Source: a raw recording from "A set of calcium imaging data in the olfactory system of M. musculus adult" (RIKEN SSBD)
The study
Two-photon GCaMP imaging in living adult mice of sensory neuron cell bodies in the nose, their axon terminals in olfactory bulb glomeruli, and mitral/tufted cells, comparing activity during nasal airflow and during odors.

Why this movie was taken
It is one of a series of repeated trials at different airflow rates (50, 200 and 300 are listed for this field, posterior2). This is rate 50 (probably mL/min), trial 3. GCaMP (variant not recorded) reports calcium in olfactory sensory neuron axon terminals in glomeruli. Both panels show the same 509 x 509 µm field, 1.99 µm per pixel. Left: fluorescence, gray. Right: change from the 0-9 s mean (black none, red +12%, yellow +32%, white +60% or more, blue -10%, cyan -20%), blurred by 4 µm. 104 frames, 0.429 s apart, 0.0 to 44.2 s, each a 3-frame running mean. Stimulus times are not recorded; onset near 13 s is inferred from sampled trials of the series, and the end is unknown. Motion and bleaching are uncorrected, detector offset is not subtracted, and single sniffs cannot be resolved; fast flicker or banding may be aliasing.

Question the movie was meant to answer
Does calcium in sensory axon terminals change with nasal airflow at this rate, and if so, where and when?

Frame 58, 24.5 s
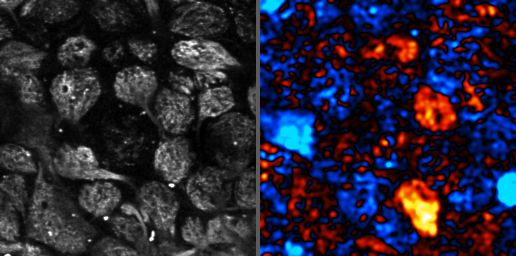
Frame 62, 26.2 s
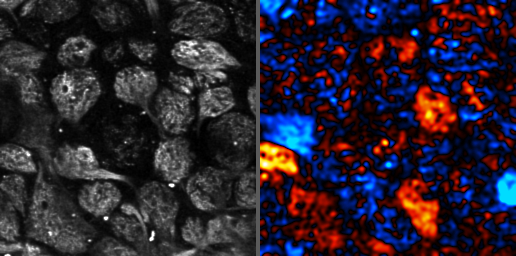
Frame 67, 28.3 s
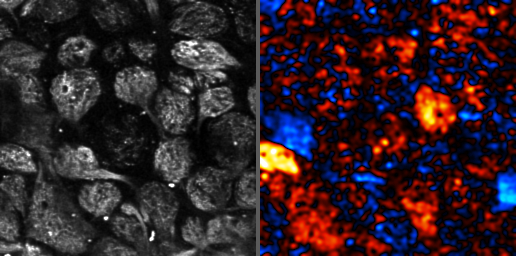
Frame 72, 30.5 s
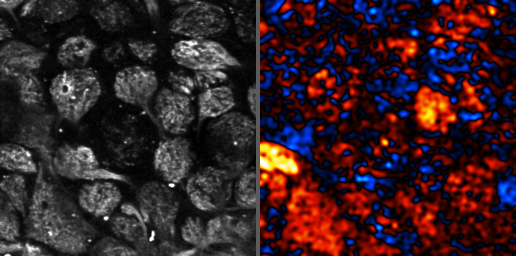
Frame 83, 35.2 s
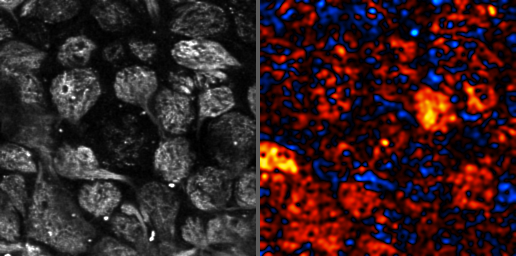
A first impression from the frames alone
Sensory axon terminals with a large, long response that begins only when the inferred airflow ends. The frames show this glomerulus low from about 15 s. It leaves the low state near 24 s, reaches about 27% by 26.2 s and about 40% by 28.3 s, holds until about 32.6 s, then decays to near baseline by 42 s. The rise fills one outline, ends sharply against tissue that is still low, and is visible in the raw fluorescence. It starts as the tapering glomerulus makes its final drop, and the notes report the same schedule in the repeat trials at this rate. Rebounds after suppression are known in the bulb but are often placed beyond the sensory neurons; here the signal is in the sensory axons. A plateau of about 8 s is too long for GCaMP decay alone, so firing probably continues. Calling it an offset response is inference, because the end of flow is not recorded.

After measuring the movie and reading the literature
A smell-nerve target that lights up after airflow
In one mouse, one cluster of smell-nerve endings dimmed while air was apparently moving through the nose and then brightened for about ten seconds, near the time the air seems to have stopped, in all four gentle-flow trials and more weakly in one faster trial, but only returned to normal in one trial at the fastest flow.

Limits first: no valve, breathing or odor trace exists, and flow duration was not varied. The end of flow and every mechanism below are inferred.

Smell receptor neurons of one type send their axons to one glomerulus, and many respond to moving air. In this field most responding glomeruli brighten at about 13 s. One at the left margin instead dims, in 6 of 6 movies, and then brightens above its resting level in 5 of 6: four of four at rate 50 (+50 to +66%) and one of one at 200 (+31%). In the one movie at 300 it only returns to baseline (+6%).

The event is real. In the main movie it goes from -15% to +61%, peaks at 28.7 s, holds for about six seconds and fades by the end. It fills one unchanged outline. Drift and clipping are too small, and the running mean only blurs its onset.

Other glomeruli drop, and hazy tissue starts recovering, at about 22.7-25.3 s, which suggests flow ended then. But the alignment is loose. Against one marker glomerulus the rise is 0.86 s early in two trials, 0.43 s late in two, and 2.57 s late at 200 and 300. A fixed delay after flow onset is not excluded. I put flow end as the cause at about 80%.

Simple rebound is insufficient: many regions are suppressed, several more deeply, without such an overshoot. Two other glomeruli do show smaller late elevations. A mechanical response to flow-off is possible; the slow rise speaks against it only weakly, since some flow-on responses at 200 and 300 are also slow.

The target's resting brightness climbs 2.5-fold over the movies, and no block outside it climbs as much. This suggests a strong, changing tonic drive, perhaps an odorant that flow removes and that later returns. Against this, the overshoot falls with baseline across six movies (r = -0.90) but not within the four at rate 50 (r = +0.55), so baseline, flow rate and order cannot be separated, and focus may have shifted.

The nearest opened paper, PMC6768483, found lateral-bulb sensory glomeruli active after odor or clean air, attributed to pressure change, with a vacuum switched on at that moment. What is left as new is a long overshoot after flow suppression in one glomerulus. PMC13066794 places OFF responses mainly downstream. Iwata et al. 2017, the likely source, could not be opened and may show this.

Deciding tests: vary flow duration with valve and breathing recorded, filter the air, randomize rates, and image the matching cell bodies.

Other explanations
1. Mechanical or pressure response to flow-off (about 25%). For: lateral-bulb OSN glomeruli respond oppositely to opposite pressure changes (PMC6768483). Against: at rate 50 flow-on responders peak at 14.2-17.2 s, 1-4 s after onset, while the target peaks about 4 s after its rise. Weak, because at 200 and 300 some flow-on responders peak as late as 18-22 s.
2. Post-inhibitory rebound within the sensory neurons (about 20%). For: suppression then overshoot. Against: of the 8-19 suppressed regions segmented per movie, only those containing the target overshoot clearly at rate 50, and several are suppressed more deeply (-25 to -45%). In 50_3, 50_4 and 200_1 the target merged with hazy tissue, so the count is approximate. Depth alone does not cause it.
3. Release of presynaptic inhibition or a breathing change at flow end (about 20%). For: axon-terminal signals can be modulated by GABA-B/D2 (PMC7335155); breathing unrecorded. Against: relief alone predicts recovery, not +50-66%.
4. Late response timed from flow onset (included in the 20% doubt above). For: same duration in all movies. Against: coincident changes elsewhere.
5. Odor pulse at valve closure: not excluded.
6. Motion, focus, clipping or display artefact (under 3% for the within-movie event): checks.
7. Slow GCaMP decay: the tapering glomerulus halves in 2.1-3.0 s, so the 6 s plateau implies continued activity (inference).

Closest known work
PMC6768483 (opened), the nearest: GCaMP in OSN glomeruli; a subset in the lateral bulb responds after odor delivery; with clean air a ventral glomerulus lost its breathing responses during air and was strongly activated when the vacuum returned. Same: OSN glomeruli low in air, active afterwards. Differs: a vacuum was switched on at that moment, breathing mice, lateral bulb. Left as new: a roughly 10 s overshoot after flow suppression in one glomerulus of 'posterior2', smaller at higher rate.
PMC13066794 (opened): OFF responses and rebound in mouse mitral/tufted glomeruli after odors, placed mainly downstream of sensory neurons.
PMC13116878 (opened): tonic glomerular activity partly driven by airflow-evoked OSN spiking; no offset rise in the passages read.
PMC7335155 (opened): OSN antagonism; GABA-B/D2 as an alternative.
PMC3578271 (abstract only): odor-offset responses in juxtaglomerular cells.
PMC6596515, PMC8260259, PMC4299258: not in the open collection. Inagaki 2020, Cell Reports (inhibition in OSNs): seen only as a citation.

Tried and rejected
Drift (at most 0.25 px) and clipping (under 1%): rejected as causes. The 3-frame running mean (about 1.3 s) blurs the onset by about a second but cannot make a 10 s event; the optical plane is single, not projected; dF/F scaling is not the cause, as the raw panel shows it, but it exaggerates the rate effect because baseline differs. The absolute trough-to-plateau rise is 0.071-0.143. Other offset-on glomeruli: the block search found none consistent, only 1-3 isolated blocks, but it excludes units still elevated at 20-23 s; glomerulus g175_110 and the triangle show smaller late elevations, roughly 10-30%. Suppression depth as predictor: rejected. Tight locking to one flow-off marker: not found. Slow rise as proof against mechanics: weakened. Baseline as sole cause of the rate effect: not supported within rate 50 (r = +0.55).

